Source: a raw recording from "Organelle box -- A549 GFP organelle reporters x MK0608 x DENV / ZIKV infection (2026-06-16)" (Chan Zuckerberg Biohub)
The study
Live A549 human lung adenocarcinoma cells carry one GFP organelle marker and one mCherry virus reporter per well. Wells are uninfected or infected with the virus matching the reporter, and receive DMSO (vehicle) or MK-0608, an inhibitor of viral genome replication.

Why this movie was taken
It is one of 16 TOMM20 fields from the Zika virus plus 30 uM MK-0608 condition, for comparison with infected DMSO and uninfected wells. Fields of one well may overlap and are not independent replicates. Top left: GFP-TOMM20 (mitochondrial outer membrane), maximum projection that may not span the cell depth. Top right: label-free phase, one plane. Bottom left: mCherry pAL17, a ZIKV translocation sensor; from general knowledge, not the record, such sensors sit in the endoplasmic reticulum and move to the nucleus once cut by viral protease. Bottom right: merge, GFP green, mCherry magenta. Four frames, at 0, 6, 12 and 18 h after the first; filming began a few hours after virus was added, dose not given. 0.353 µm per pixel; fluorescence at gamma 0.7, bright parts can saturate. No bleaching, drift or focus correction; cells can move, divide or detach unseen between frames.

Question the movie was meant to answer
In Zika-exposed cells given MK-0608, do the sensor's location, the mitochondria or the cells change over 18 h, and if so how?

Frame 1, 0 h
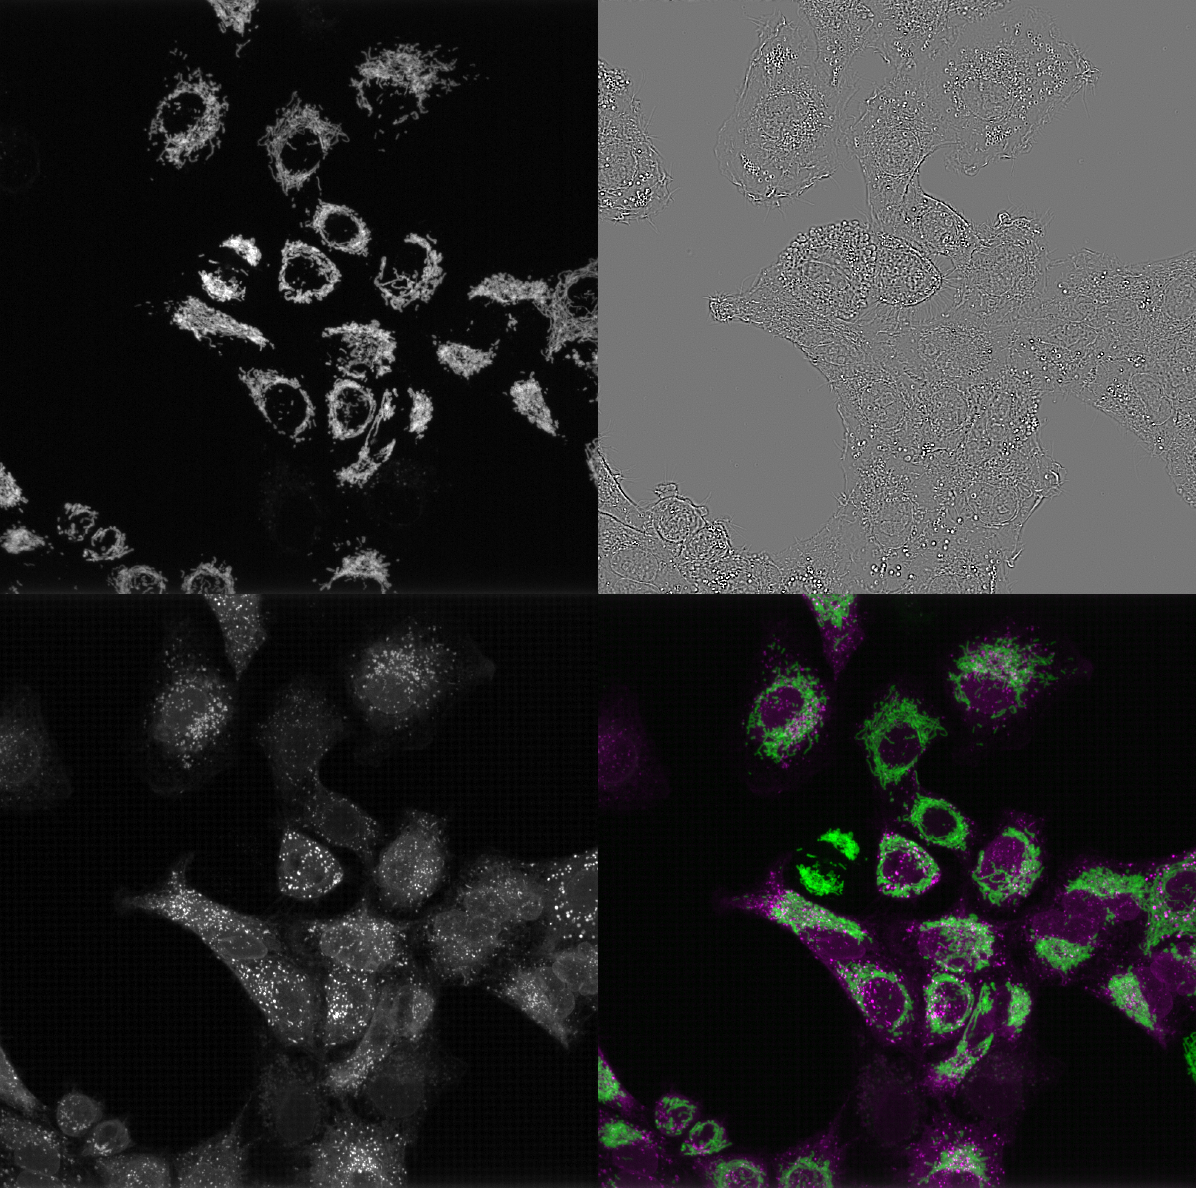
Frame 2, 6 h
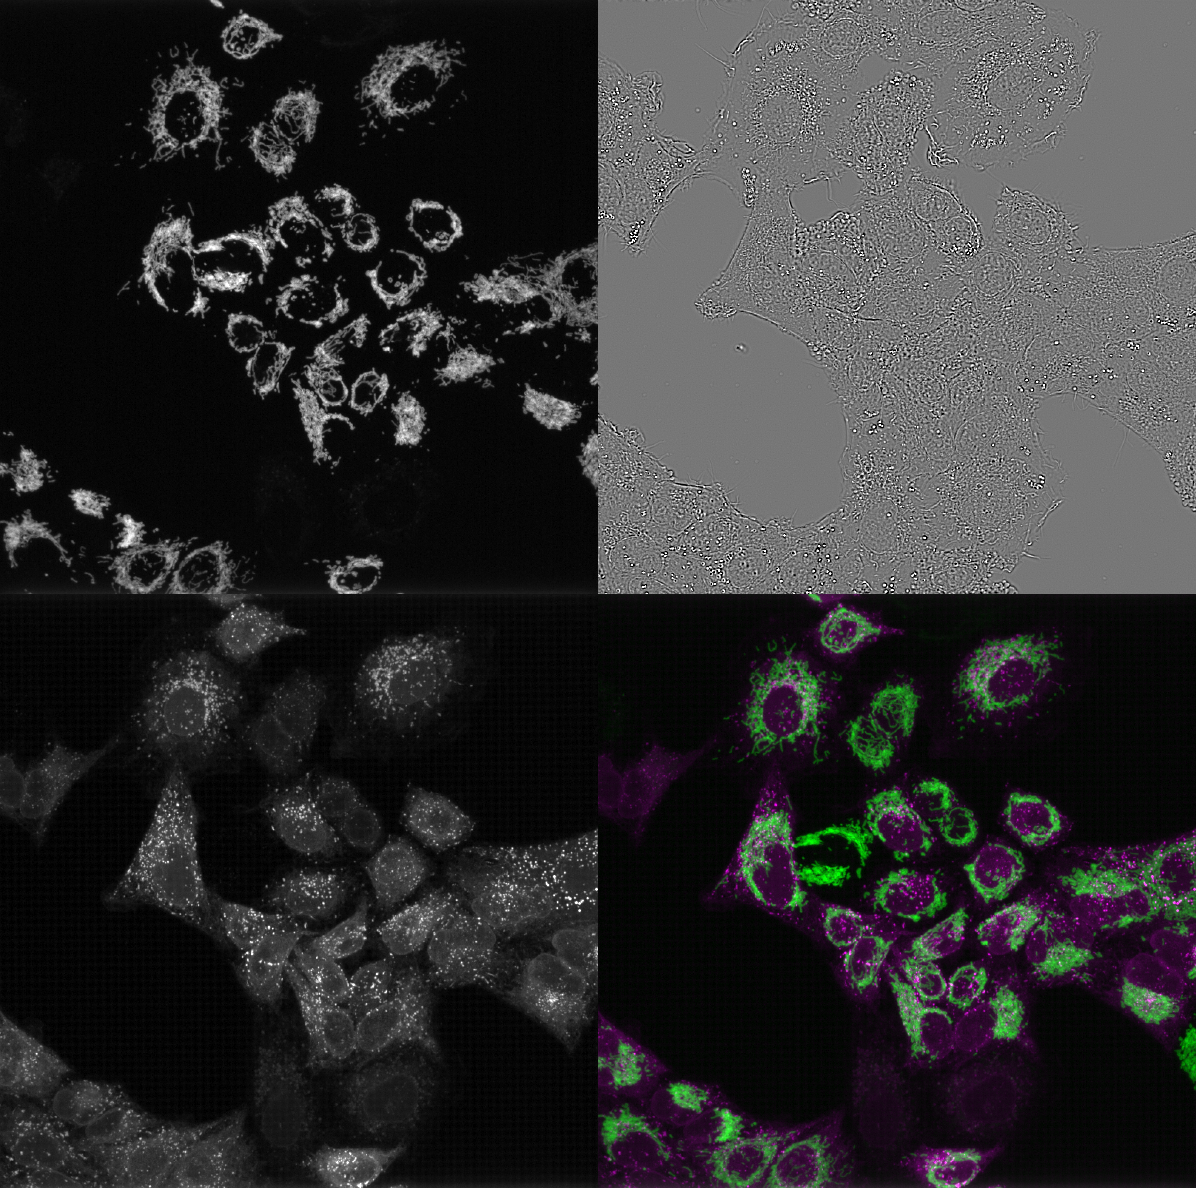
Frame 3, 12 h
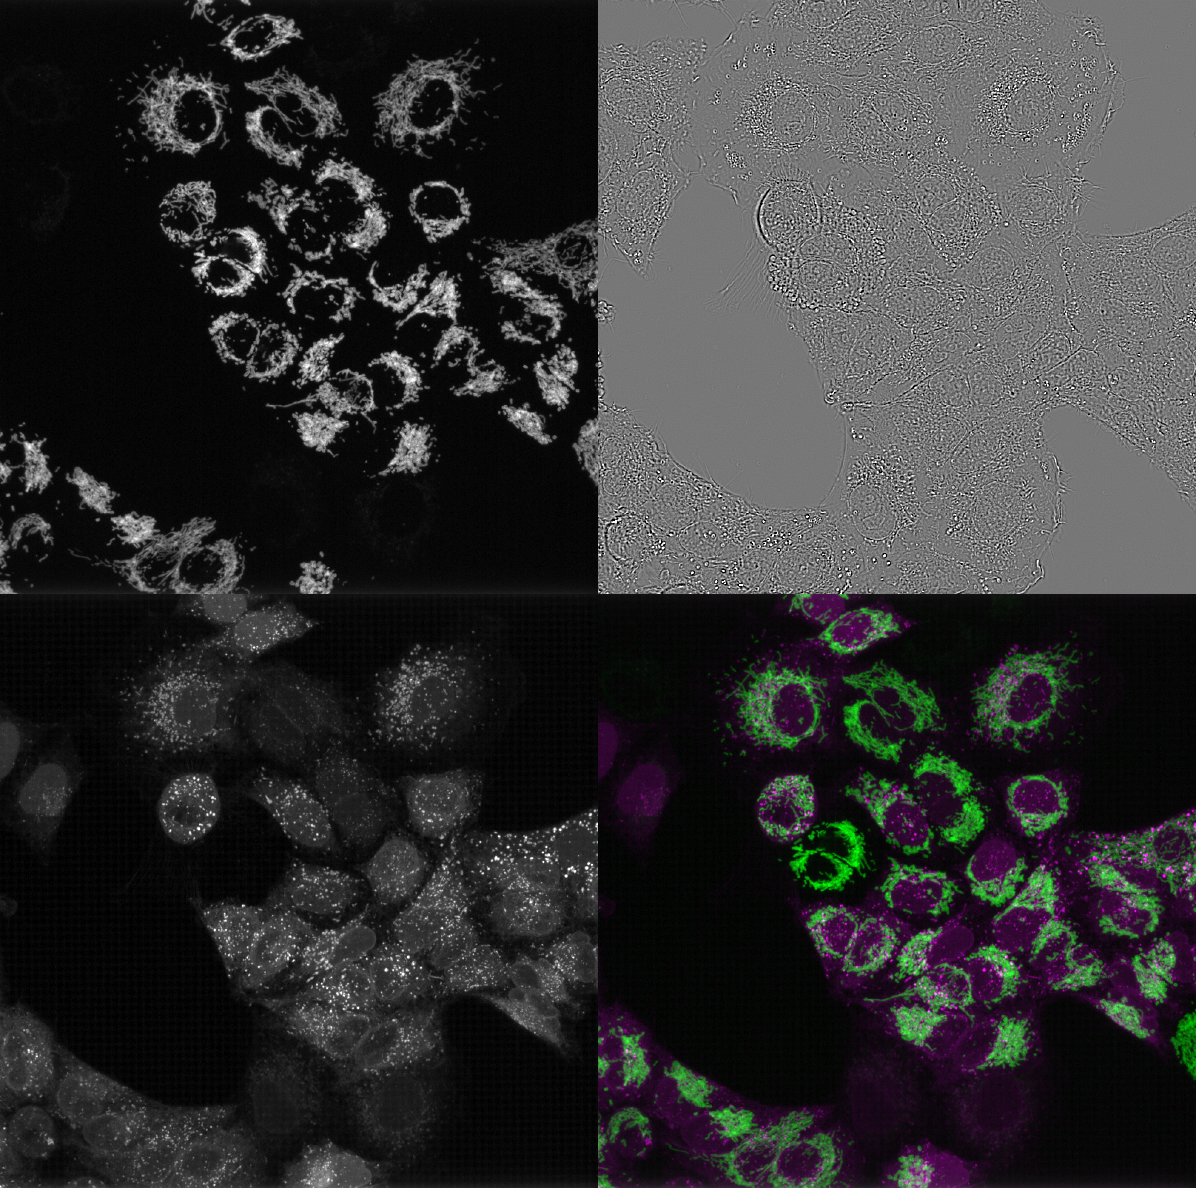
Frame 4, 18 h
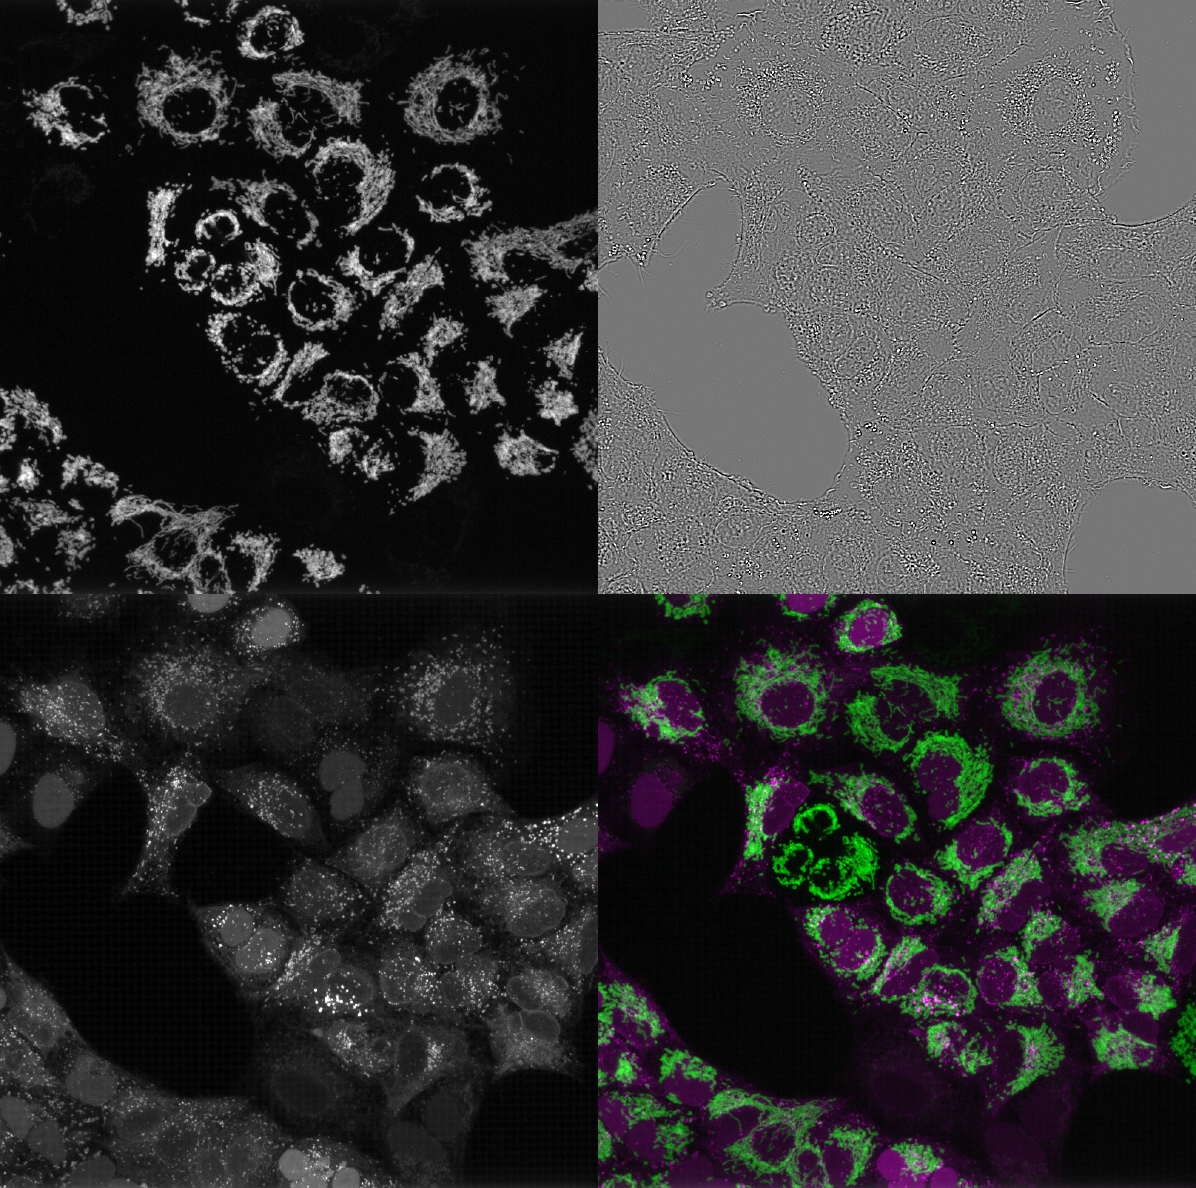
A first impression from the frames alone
A minority of cells move pAL17 into the nucleus late, despite MK-0608, while close neighbours do not. Frames: from 12 h a few nuclei become smooth and brighter than their cytoplasm, and by 18 h roughly a quarter of sensor-bearing nuclei look this way. Most neighbours keep puncta over haze. Knowledge: viral protease releases the sensor, and a drug blocking genome copying should leave only the small protease pool made from incoming RNA, which should not keep rising. Inference: a late, scattered, brightening signal fits breakthrough replication in some cells, perhaps from a higher viral dose, poor activation of the nucleoside analogue, or a variant polymerase. Slow build-up of cleaved sensor from a small early protease pool is still possible.

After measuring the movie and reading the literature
Zika sensor still fires, later, under MK-0608
In Zika-exposed lung cells given 30 µM of a drug that blocks copying of the viral genome, the infection sensor had still entered 14 of 46 nuclei in this field and 47 of 76 in a second field of the same well after 18 hours, and the second field lagged behind the one infected field without drug that was examined.

What is not tested comes first. No movie here measures viral protein or RNA, and I saw one infected field without drug, so why the sensor moves and whether the drug delays it are inferences.

The observation itself holds. In the main field 14 of 46 nuclei pass a ratio-and-texture rule at 18 h. In a left-edge cell the nuclear signal went 39, 90, 137 units at 6, 12 and 18 h while its cytoplasm went 37, 19, 16, which is what a released sensor should do. Two well-spread unconverted cells stayed flat, against a gain or focus change. The rule is imperfect: one compact cell passed it at 6 h though by eye it was not converted. Projection can lay cytoplasm over a nucleus, but would give punctate haze, not a smooth sharp-edged fill.

It appears in infected wells only, as far as counted. None of 55 nuclei passed in the one uninfected, drug-treated field scored by hand. An automatic, imperfect detector gave 0-2 objects per frame in three uninfected fields against 9-39 per infected field at 18 h.

"A minority" describes this field and not the well. In a second drug field 47 of 76 nuclei had converted by 18 h, near the vehicle field's 37 of 58. At 12 h that drug field had 8 of 40 and the vehicle field 23 of 42. This fits delay. But the two drug fields differ twofold, and pooled they give 61 of 122, so a lower final fraction under drug is not excluded. Lobed nuclei were fewer in the second drug field (22% against 59%), but 40% in the main one, so I make no claim from shape.

The best explanation, at about 65%, is incomplete block of genome copying. In Vero cells the drug's EC50 is 1.3-20 µM by assay, RNA fell 1.7 logs at 22 µM, and potency fell with addition after about 10 h. Against this, antigen was almost absent at 11 µM there. Slow accumulation of sensor cut by protease from incoming genomes stays open at about 20%. A resistant variant is unlikely, as too many nuclei convert too soon.

Five adjacent pairs converted together, two of them likely sisters. They were noticed after conversion, with no count of discordant pairs, so shared inheritance is a lead. The vehicle field is patchy too, so patchiness needs no drug-specific cause.

The record reports no result. The nearest paper opened, PMC5850402, shows asynchronous conversion of a Zika sensor in A549 cells from 8-9.5 h. What is left as new is this readout under MK-0608 in two fields of one well: a new case of a known kind.

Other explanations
1. Protease from incoming genomes only, cut sensor accumulating slowly (about 20%). For: late, dim signal; sensor is cumulative. Against (weak): 47/76 in D5_2 by 18 h, near DMSO; tracked nuclei still rising at 12-18 h. Untested.
2. Drug added late, poorly activated in A549, or lost. This is a cause of incomplete inhibition, not separable; time of addition is not in the record.
3. Well difference in virus dose or timing, with no drug effect on timing (about 10%, could coexist). For: one field or well per arm. Not excluded.
4. Resistant polymerase variant (<2%). Against: too many nuclei convert within a day.
5. Non-viral leakage, division or drug toxicity (<3%). Against: 0/55 in uninfected + drug.
6. Imaging or display artefact (<2%). Projection could lay puncta or cytoplasm above a nucleus over it, and how the sensor channel was projected is not stated; but that would add punctate haze, not a smooth, sharply bounded nuclear fill with cytoplasm falling. No averaging was used. Gamma was undone; measured nuclei are below saturation; 6 h sampling can hide the exact onset.
7. Why patchy: unequal viral dose or timing versus unequal drug activation, undecided; the DMSO field is patchy too.

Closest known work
PMC5850402 (opened, passages; nearest): A549 cells with a Zika NLS-GFP sensor cut by NS2B-NS3. Translocation first seen at 8-9.5 h, none in mock, fraction rising to 28 h then plateau; cleavage dose-responsive. Same cell type, virus and readout; no MK-0608 arm in the passages read.
PMC4862633 (opened, passages): 7DMA inhibits Zika in Vero cells, dose-dependent and incomplete near 22 µM; late addition loses potency. Same drug; bulk or fixed readouts.
PMC9640912 (opened, passages): FlavER reporter, dengue translocation from about 8 h, per-cell half-times.
PMC12336820 (opened, passages): same reporter family, cleavage kinetics depend on sequence and ER location.
PMC10627821 (abstract only): cell-to-cell replication heterogeneity, EMCV.
LEFT AS NEW: only the combination, a live translocation sensor in A549 under MK-0608, with counts at 12 and 18 h, in two fields of one well.

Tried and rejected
Detector count as a fraction: rejected, it misses dim, touching and lobed nuclei; kept as a specificity check (it fires on visibly converted DMSO nuclei; it also gave 2-3 hits at 0 h in C5_2, before conversion). Ratio alone: rejected for compact cells; texture limit added, which still let one 6 h false positive (C1) through. Overlap of D5_8 and D5_2: best correlation 0.50 at a small corner (54,600 px) where the cell-free gaps do not match; treated as chance, not proven. Repeated frames: consecutive correlations 0.2-0.4 exclude them. Not run: blind rescoring, a concordance test on pairs chosen before conversion, whole-field hand score of the main field at 12 h, hand scoring of B5_5 and A5_4, further DMSO and drug fields (opening limit used).

